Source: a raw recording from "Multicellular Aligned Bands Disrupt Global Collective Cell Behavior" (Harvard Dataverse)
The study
The authors confine primary pig aortic valve interstitial cells to circular collagen islands, nominally 400 µm across, on soft (~20 kPa) polyacrylamide gels, and study how the cells organise and behave as a group. The cell type is inferred from the paper; the files are unlabelled.

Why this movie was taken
It is one of several islands imaged about daily with calcium depleted by 1 mM EDTA from 24 or 48 h after seeding; this one is in the 48 h group. Untreated daily islands come from a separate experiment. The image is 20x phase contrast (grey), with no fluorescent marker; 0.70 µm per pixel, field 694 µm, single panel. There are 3 frames: culture day 2 (0.0 h), day 3 (23.2 h) and day 4 (46.9 h). EDTA is inferred to have been added just after frame 1 and kept to the end. Single cells cannot be followed between frames. Focus, contrast and position vary between visits, and frames are not registered. Images were binned 2x2, background-flattened and shown at one fixed contrast.

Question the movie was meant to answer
What happens, if anything, to the shape, arrangement and coverage of cells on the island over about two days with calcium depleted?

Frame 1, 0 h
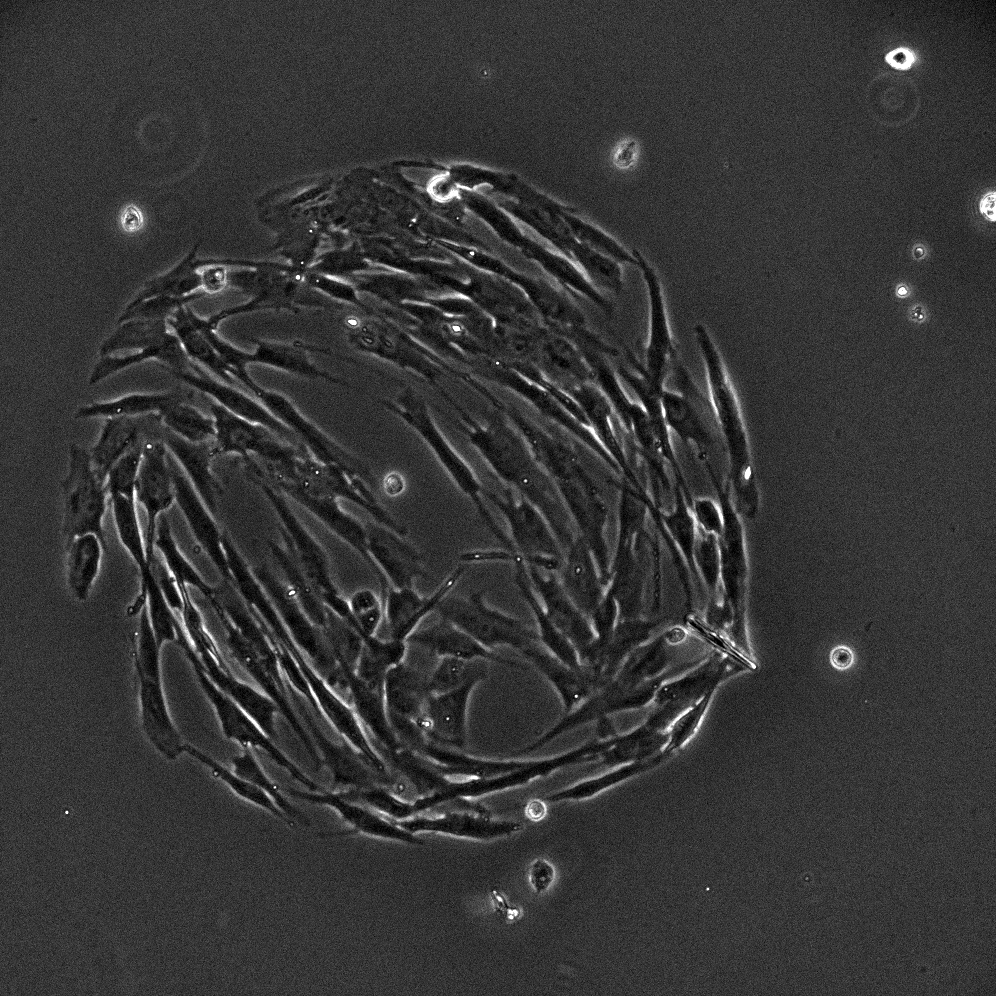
Valve interstitial cells are the fibroblast-like cells that maintain the collagen-rich matrix of the aortic valve. Here they grip a collagen island through integrins and pull on the soft gel with actomyosin, while the bare polyacrylamide around it gives them little to hold. Cells of this type also join through cadherins, which need extracellular calcium to bind, so neighbours can pass tension to one another. EDTA should weaken those junctions. It is not a clean cadherin test, though: culture medium typically holds nearly 2 mM calcium, so 1 mM may deplete it only partly, and chelation could also affect integrin adhesion, which depends on divalent cations, and calcium signalling.

Before the inferred EDTA addition, the cells are well spread and already organised as a group. Most are long spindles. Around most of the rim they bend along the circular boundary, but the rim is not yet closed: a deep notch and several bays break it at the upper left and left, where some cells end pointing outward. Interior cells lie side by side in oblique bundles, a pattern expected when elongated cells align with both an edge and their neighbours. The sheet is not confluent: open gaps remain between bundles, and smooth concave cell edges around the round gap in the lower interior suggest contractile tension held between anchored points. The few rounded cells off the island are probably unattached or dying.

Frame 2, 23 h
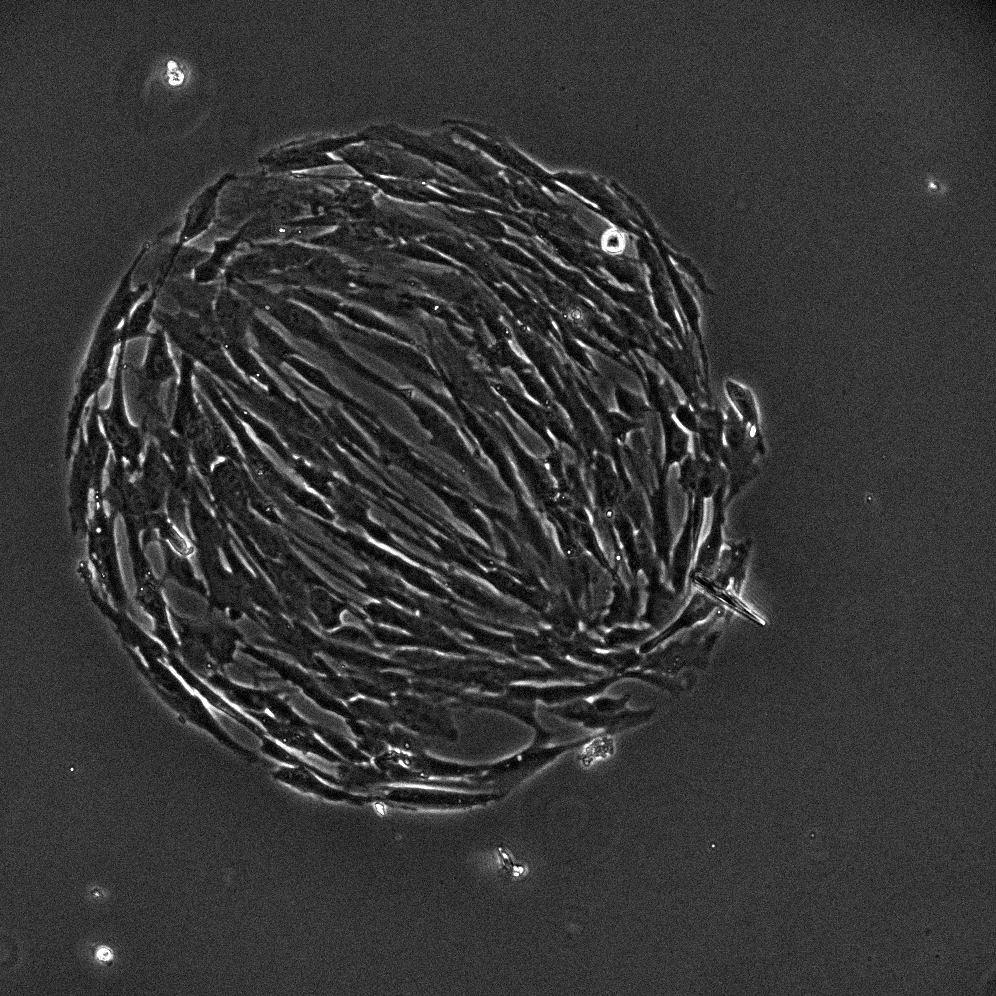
The group has become denser and more ordered, with no sign of the dispersal or widespread rounding that a severe loss of adhesion would produce. Spindle cells now occupy most of the formerly open interior, packed into narrow, near-parallel bundles: a line drawn across them meets roughly 7 dark spindles per 100 µm, against about 5 a day earlier. Proliferation may have supplied part of this gain, but spreading, elongation and migration could also fill the space, and cells were not counted or seen dividing. Crowding then favours alignment: cells follow the edge outside and one another inside, and the bundles converge near two opposite sides of the island. Spindle cells aligned with the edge of a disc are described in the same way, as a layer with two symmetric orientation defects (PMC8767198).

The rim remodels in both directions. Cells have closed the notch and bays on the upper left and left, whereas on the right and lower right the edge is now ragged, with an indentation beside a rim cell that bulges outward and a margin drawn back from the outer tip of a needle-like fragment. Continued spreading over the collagen shows that integrin grip persists, and smooth concave margins around the remaining gaps suggest actomyosin tension does too. Slender clefts between neighbours could reflect weakened cadherin contacts, but gaps existed before EDTA and narrow, thicker cells also produce bright phase edges. This outcome fits partial calcium depletion, or alignment that needs little cadherin; without a matched untreated island, a slowed response cannot be excluded.

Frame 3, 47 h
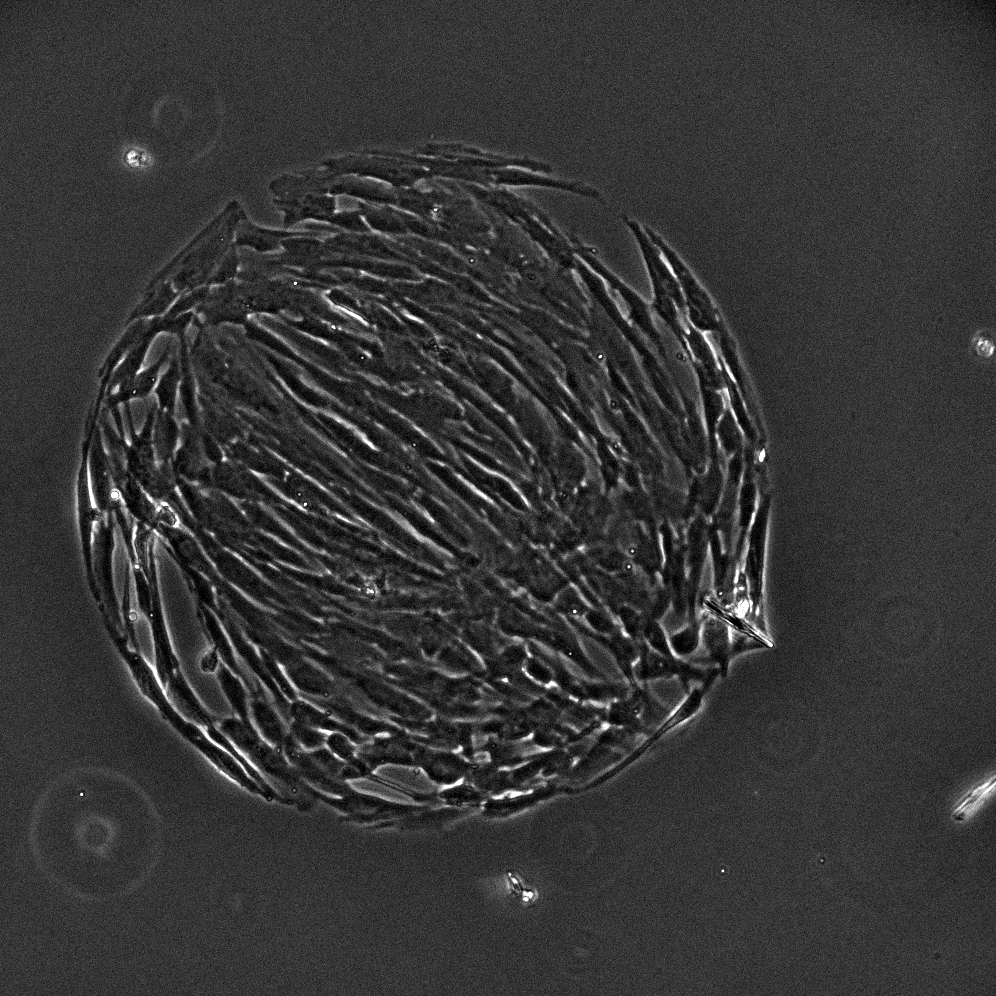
The interior keeps its cohesion and order while the rim rearranges, opening in some places and closing in others. The widest clefts between inner bundles have narrowed or closed, but the spindles are spaced about as closely as a day earlier, roughly 7 per 100 µm, so most of the crowding was already in place. They still run obliquely in near-parallel rows. Inside the lower-right convergence, cell borders blur and directions mix, perhaps where cells overlap. The large lower gap has mostly filled.

At the upper right, rim cells that formed a nearly continuous arc now end in tapered tips on either side of a bare wedge; at 23 h a pocket holding a rounded cell lay just beneath that stretch of rim. A smaller notch has reopened at the upper left, where the rim was also broken before EDTA, and a gap over 100 µm long now parts rim cells from inner cells at the lower left, where shorter gaps were present at both earlier visits. Meanwhile the ragged right and lower-right rim has refilled and again meets the tip of the needle-like fragment, so gaps in the outer zone as a whole have not grown. Tension along the edge, with weakened cadherin contacts or integrin grip, could let the rim part locally, but cell loss or migration could open the same gaps. The island's outline has not shrunk appreciably, so neither wholesale detachment nor collapse has occurred; without an untreated match, EDTA's role in the rim gaps remains unproven.

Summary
Valve interstitial cells grip a collagen island through integrins, pull on it with actomyosin and align with the boundary and each other. Cadherins, which need extracellular calcium, can join neighbours.

At 0 h, before the inferred EDTA addition, spindle cells already curve along much of the rim and lie in oblique interior bundles with wide gaps between them; the rim is broken at the upper left and left. By 23 h they fill most of the interior as dense, near-parallel rows, through some mix of proliferation, spreading and migration that the movie cannot separate. The left rim closes while the right and lower-right rim becomes ragged. By 47 h the widest inner clefts have narrowed and the right rim has refilled, while a wedge has opened at the upper right, the upper-left notch has reopened and a long gap separates rim from inner cells at the lower left.

The rim therefore remodels, both opening and closing. Matched to fixed debris, the island's outline barely moves, so adhesion to the collagen evidently persists.

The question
Over two days with calcium depleted, coverage rises, the cells become more crowded and stay elongated, and the bundles keep their orientation to within about 15°. The clearest change is between 0 and 23 h: spindles across the bundles rise from about 5 to 7 per 100 µm and then stay there. Gaps wider than about 12 µm take up roughly 16%, 6% and 4% of the interior at the three visits, but 23%, 18% and 18% of the outer zone. There is no widespread rounding, dispersal or collapse.

The movie answers the descriptive question clearly for this one island, but it is not typical of its group. In two other 48 h EDTA islands of the same series (A2 ROI5 and ROI7), the inner sheet draws back from a surviving ring of rim cells, with gaps already present before EDTA; in a third (B1 ROI4) the group collapses to a strip with a rounded clump. Such retraction shows that cells can still pull together after EDTA is added. In rat embryonic fibroblasts, the chelator EGTA weakened cadherin adhesion without changing single-cell traction, and edge cells lay along the boundary (PMC8478414); here they did so before EDTA. Without a matched untreated island, or a measure of free calcium or cadherin contacts, it cannot show whether EDTA slowed filling, opened the rim or did nothing.

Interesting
1. The cells keep one bipolar axis. Bundles converge near the upper left at all three times and near the lower right clearly from 23 h; at 0 h the lower order is still disturbed by the round gap. Early alignment may template later cells. The persistence is fairly sure, the cause is not. Track cells continuously and map orientation across many islands.

2. Cell borders blur and directions mix roughly 100 µm inside the lower-right convergence at 47 h. In myoblast sheets, stationary orientation defects gather cells, and those at the curved head climb over the straight tail to start a second layer (PMC10019763). The blurred cells lie on the tail side, but confidence is low, because focus could contribute. Confocal stacks of nuclei and actin would test for overlap.

3. Cells at the lower-right rim meet a needle-like fragment, where the outline forms a corner at 0 and 47 h. The fragment stays within about 2 µm of its place relative to fixed debris, so it may be an extra anchor that concentrates tension and biases the nearby convergence. The contact is fairly clear; its mechanical role is a guess. Compare islands with and without fragments, use traction microscopy, or cut the corner by laser and measure recoil.

